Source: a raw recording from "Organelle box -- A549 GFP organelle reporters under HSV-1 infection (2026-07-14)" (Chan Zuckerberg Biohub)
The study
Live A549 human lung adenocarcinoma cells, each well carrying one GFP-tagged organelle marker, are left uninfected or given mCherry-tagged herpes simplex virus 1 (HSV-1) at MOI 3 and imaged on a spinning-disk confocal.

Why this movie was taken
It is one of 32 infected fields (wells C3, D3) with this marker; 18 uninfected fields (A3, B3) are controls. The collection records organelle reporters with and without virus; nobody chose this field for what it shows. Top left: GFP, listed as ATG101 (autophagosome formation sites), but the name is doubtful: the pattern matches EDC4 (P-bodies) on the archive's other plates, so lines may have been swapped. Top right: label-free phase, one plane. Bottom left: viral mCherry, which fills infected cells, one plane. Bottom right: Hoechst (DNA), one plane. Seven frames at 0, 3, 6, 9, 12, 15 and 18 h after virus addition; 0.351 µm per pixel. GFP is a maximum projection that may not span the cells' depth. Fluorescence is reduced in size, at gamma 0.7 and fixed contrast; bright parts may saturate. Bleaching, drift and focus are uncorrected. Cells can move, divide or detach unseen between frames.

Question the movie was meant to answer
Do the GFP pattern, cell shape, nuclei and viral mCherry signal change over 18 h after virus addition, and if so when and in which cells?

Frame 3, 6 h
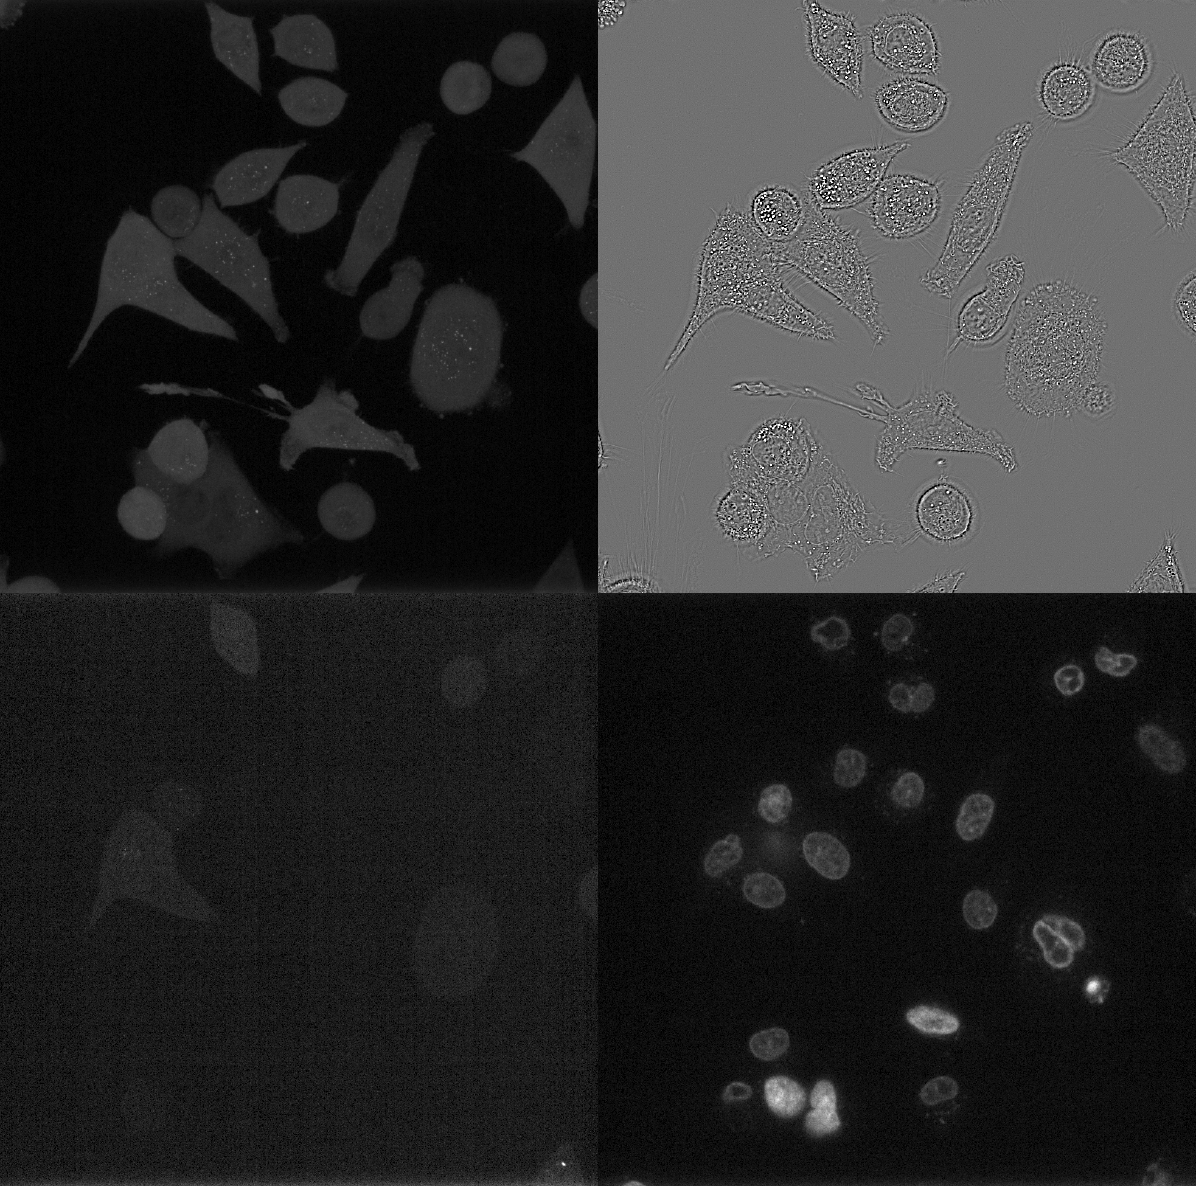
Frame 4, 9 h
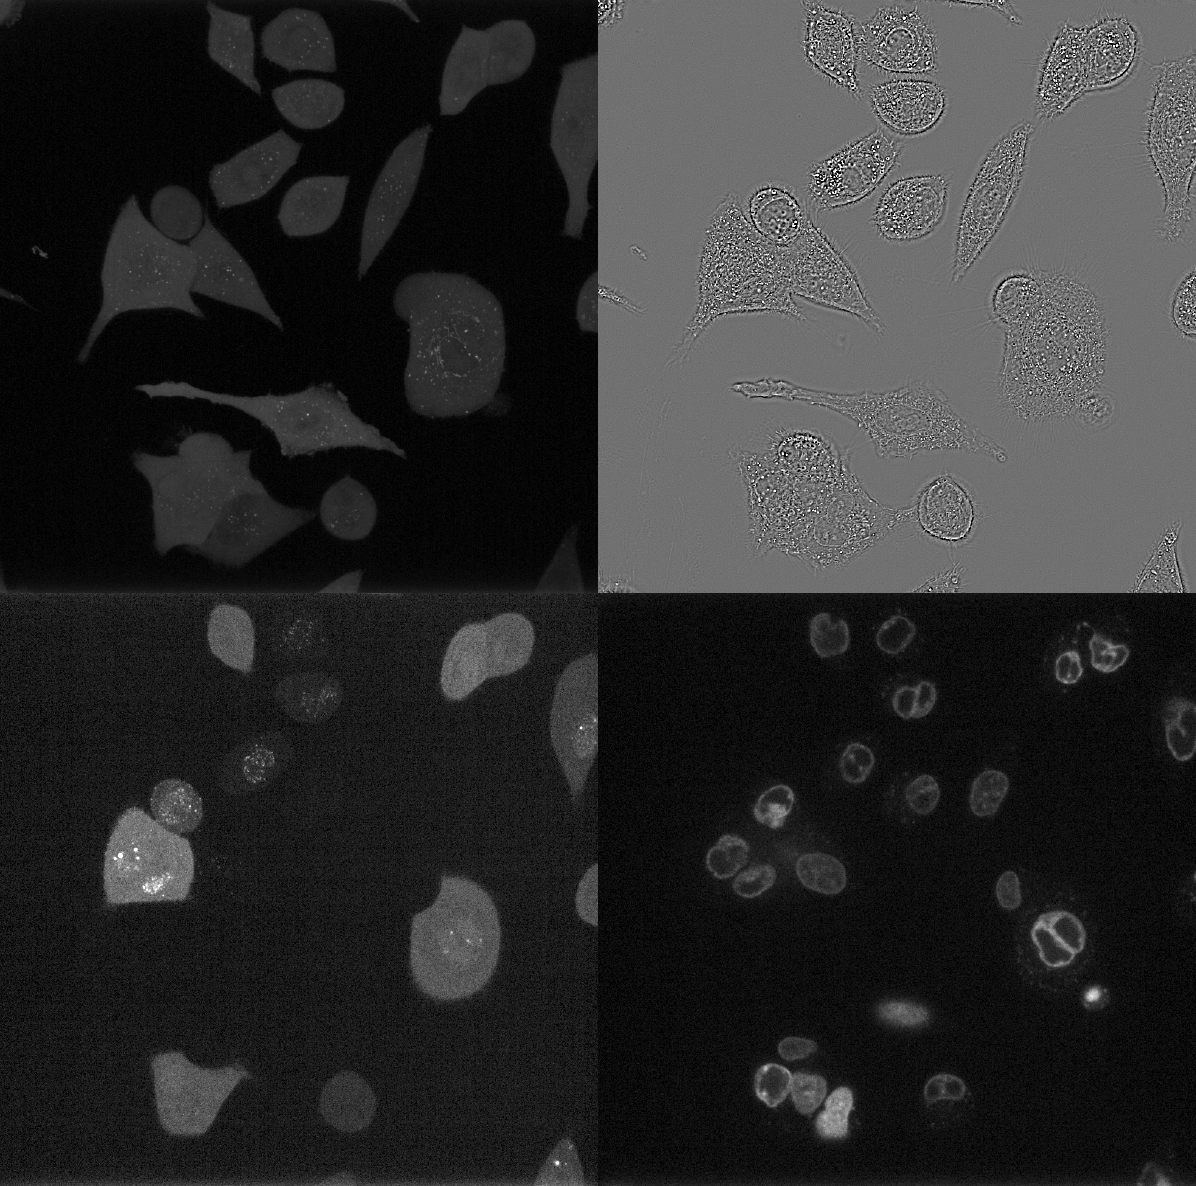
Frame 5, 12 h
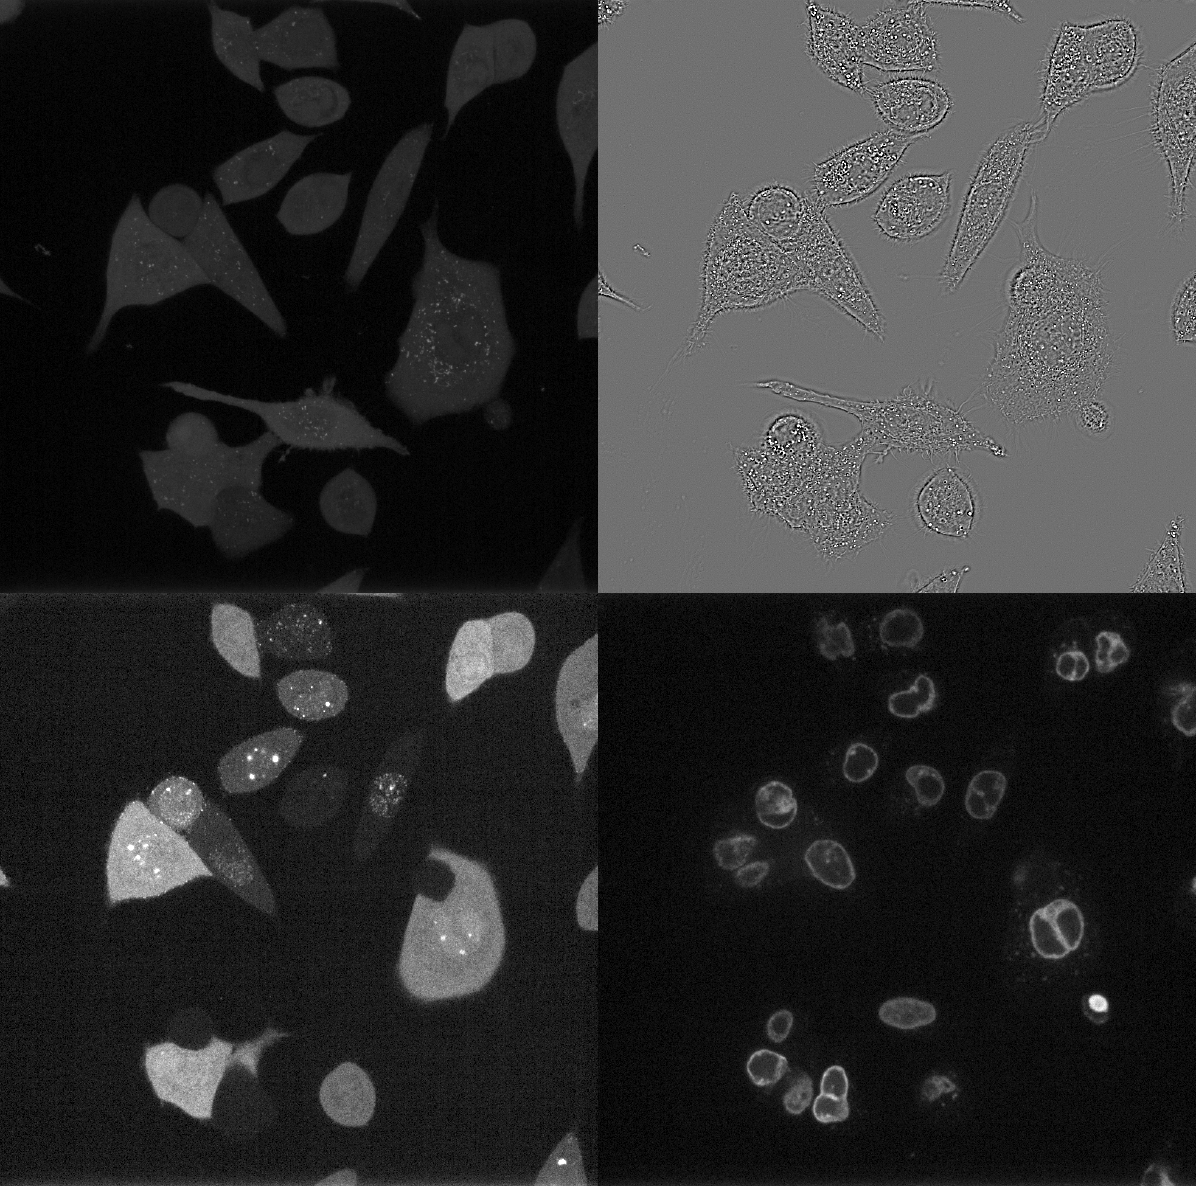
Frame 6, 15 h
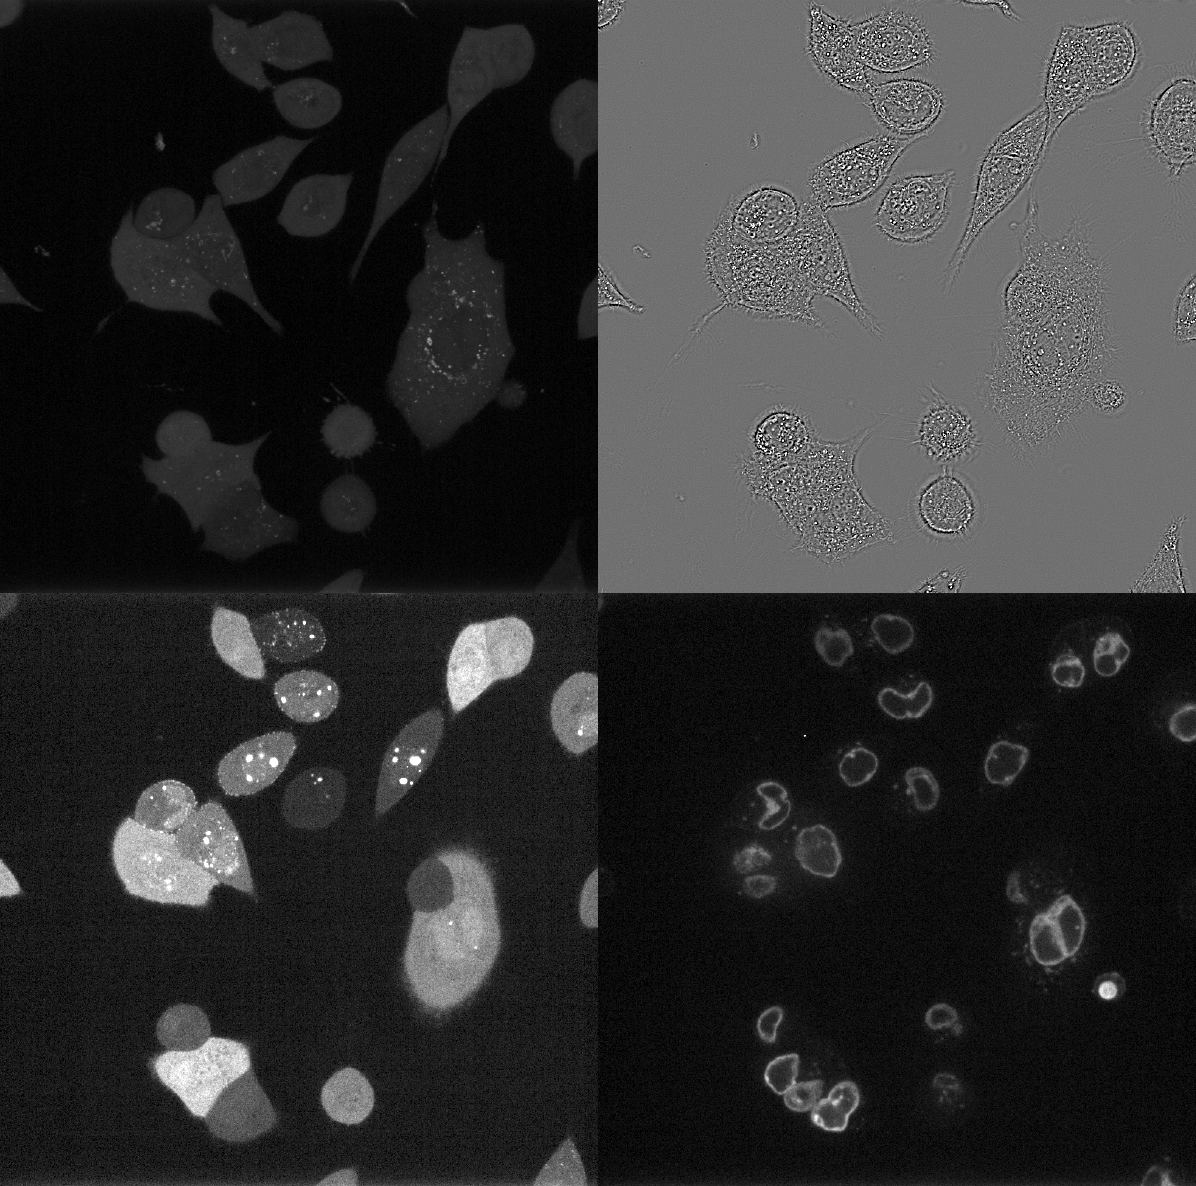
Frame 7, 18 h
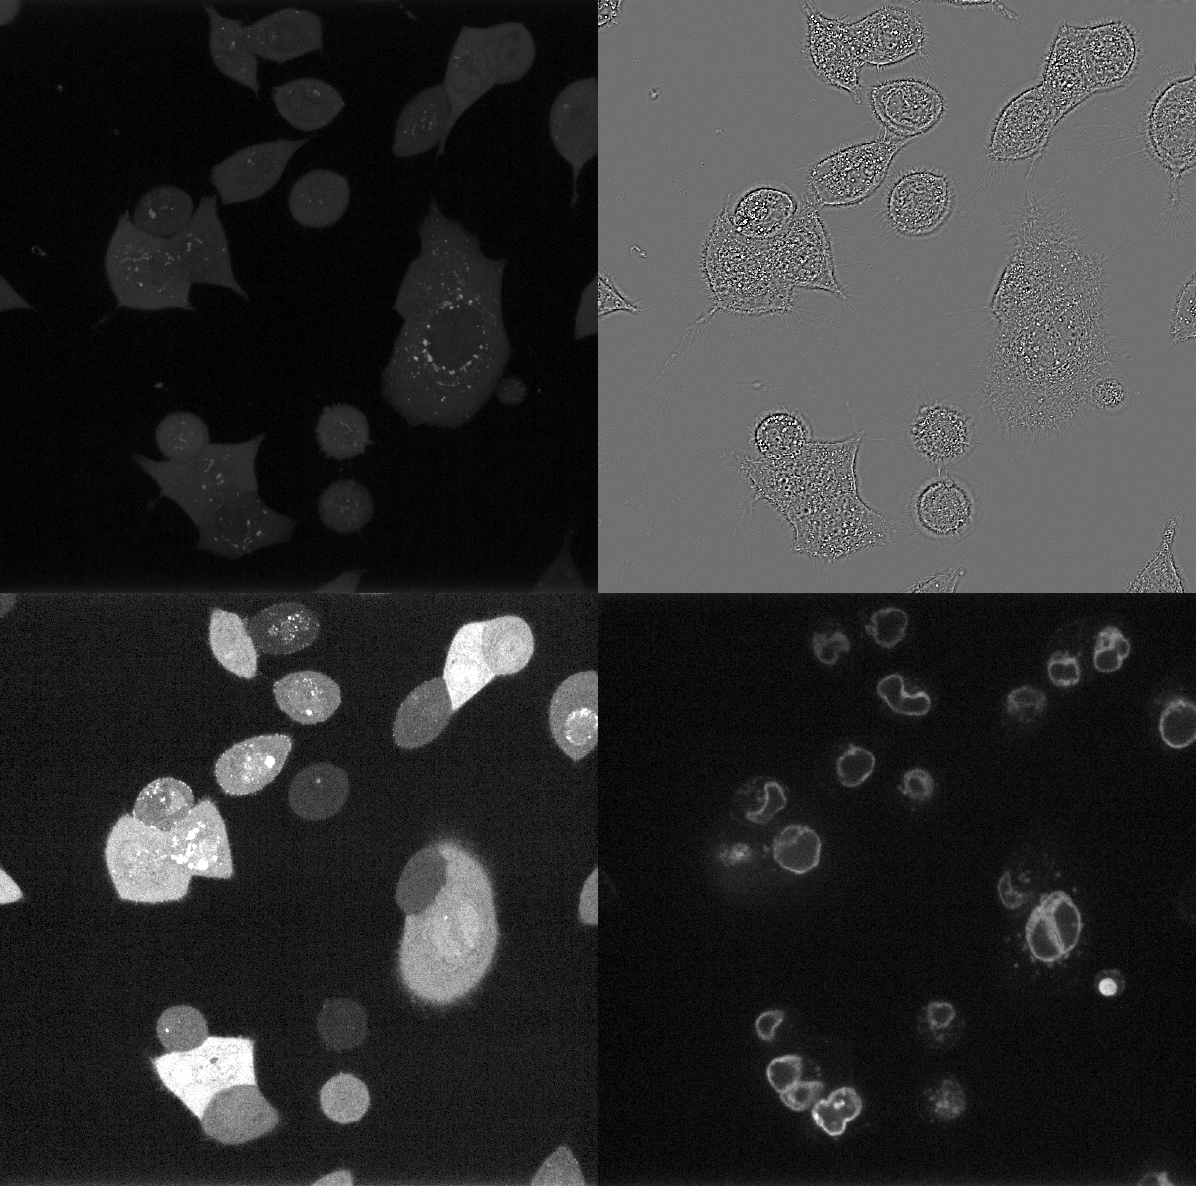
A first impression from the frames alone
Two infection phenotypes in one field: nuclear mCherry foci with dim cytoplasm, or diffuse filling without foci. Seen: some cells show nuclear foci while the rest of the cell is still dim; others fill brightly and show no foci at any sampled time. The background says only that mCherry fills infected cells, so the foci are unexplained. Late starters take either route: the spindle and tapered cells show foci, while the lower-left cells brighten diffusely between 12 and 15 h. Onset time alone therefore does not explain the split. Inference: the stock may mix viruses whose mCherry stays attached to a viral protein with ones that release it, or viral gene expression may differ between cells. The binucleate and two-armed cells combine foci with strong filling, so the split is not absolute; co-infection could give this.

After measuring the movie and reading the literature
Viral red label: speckled nuclei or even glow
In cells infected with a red-labelled herpes virus, some show bright red specks in the nucleus from the start while others fill evenly with red, but the cells form a range rather than two clean groups, and specks like these are already known from viruses whose capsid protein carries a fluorescent tag.

The first reader saw two patterns of viral mCherry. Both are in the pixels, but the claim of two phenotypes is too strong. In the main field, several cells announce infection with nuclear specks while the rest of the cell is almost dark: the central spindle cell at 12 h reads 20 in the nucleus, 6 in the cytoplasm, with 17 foci. Others, such as the upper spindle cell, brighten evenly from 6 h with no focus called. Specks and even fill occur in three of three further infected movies and not in the one uninfected movie opened.

Across 58 tracked nuclei, 17 had three or more foci, 15 had one or two and 26 had none. Eleven of the 17 had at least three foci at first detection, and their signal is more nuclear at onset (permutation p=0.0004), mainly in the main field. Against a clean split, the counts fit one broad distribution better than two groups, and brightness at the end does not differ. Fifteen of the 26 no-foci tracks last only two frames, at least one shows faint specks on enlargement, and strong added foci are mostly missed in very bright cells. Of the five apparent losses of foci, four fall in that bright range. The first reader's spindle cell looks diffuse at 18 h, but its Hoechst is blurred.

Foci cells also tend to have dots away from the nucleus. My first count was 11 of 16 against 2 of 26; excluding dots near the nuclear mask it is 7 of 16 against 2 of 26 (p=0.028), so the effect is weaker than it first seemed. Fine nuclear speckle, larger foci and cytoplasmic puncta are described for viruses with a fluorescent VP26 capsid protein. I infer a fusion of that kind; the record does not name the construct.

The cause of the range is untested. One virus whose tagged protein assembles or aggregates to different degrees fits the continuum and the cells that are diffuse first. A mixed stock with co-infection fits the speckled-first cells and the no-foci cells followed longest. A deliberate mixture of VP26-mRFP and free-dTomato viruses gives both appearances in neurons. Onset time does not explain the main field, but could contribute in well D3. One plane every 3 h cannot decide; single-plaque clones, a blot for free mCherry and z-stacks could.

What remains new is a count of this mixture in one nominal HSV-1 stock, and a caution against reading this red channel as a plain infection fill.

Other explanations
1. Mixed stock of fused and free mCherry, with co-infection (about 30%). For: the same 11/17 speckled-first and 11 long-followed no-foci cells; two such viruses mixed on purpose give these patterns; edge dots are rarer in no-foci cells. Against: no two-group structure in the counts (BIC 239 v 257), although co-infection at MOI 3 could blur it; nothing genetic is available.
2. Cleavage of a fusion to free mCherry in some cells (about 10%). For: the even fill grows with time in most cells. Against: even fill is the first signal in most no-foci cells. Not testable here.
3. Single plane, 3 h gaps and poor sensitivity in bright cells (about 15% as the whole explanation). For: low recovery above 120; 15/26 no-foci tracks have two frames; the spindle cell changes while its Hoechst blurs. Against: restricting to levels below 120 leaves 27 none v 17 with >=3, and onset N/C differs.
4. Onset time alone: not consistent. No-foci cells start as early or earlier in the main field (frames 3-5 v 4-5), but later in D_3_0 (all frame 5 v all frame 4) and mostly later in D_3_1. So timing may contribute in well D3.

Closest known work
Nearest: PMC3116869 (opened at passages): VP26-mRFP pseudorabies virus gives speckled nuclei then cytoplasmic puncta; a second virus with free dTomato fills the cell. Same two appearances; there two known viruses were mixed on purpose, in rat neurons.
PMC3432071 (opened at passages): tagged HSV-1 VP26 forms nuclear aggregates depending on tag, cell type and stage. Same foci; no diffuse-only class in the passages read.
PMC4664988 (opened at passages): review; mCherry-VP26 in PRV with capsid puncta and large aggregates; mixed plaque sizes after reconstituting one FP-VP26 virus. Stock variation there is in plaque size, not label pattern.
PMC10901367 (opened at passages): dual-reporter HSV-1 with mCherry-VP26. Shows such a red HSV-1 is in use.
PMC7948757 (opened at passages): infection stage varies widely between cells at MOI 3.
PMC12153267, PMC6570482 (abstracts only): cell-to-cell variation in HSV-1 expression.
Left as new: counts of speckled, intermediate and even cells in one nominal HSV-1 stock in A549 cells.

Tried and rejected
Two-class structure: not supported. Brightness as the cause: final levels do not differ overall (p=0.50), though 4 of 6 main no-foci cells exceed 130. Hoechst rim index: no difference, noisy. Saturation: no main nucleus is more than 20% saturated before 18 h (2 at 18 h), but C_3_5 has 3 at frame 6 and 8 at frame 7, and D_3_1 has 1 at frame 5 and 2 at frame 6. N/C is unreliable in touching cells; outliers were removed in a check. Tracks that were already positive when first linked, including the two-armed cell, are not in the 58. Foci and no-foci tracks were viewed as enlarged crops; no gross mislink was seen, but this is not proof. False positives: above-threshold spots occur in 1 mCherry-negative nucleus in the uninfected movie and 3 in main before 6 h, never >=3 in mCherry-positive nuclei there. mCherry is a single plane, so projection cannot create the foci, but focus can hide them.

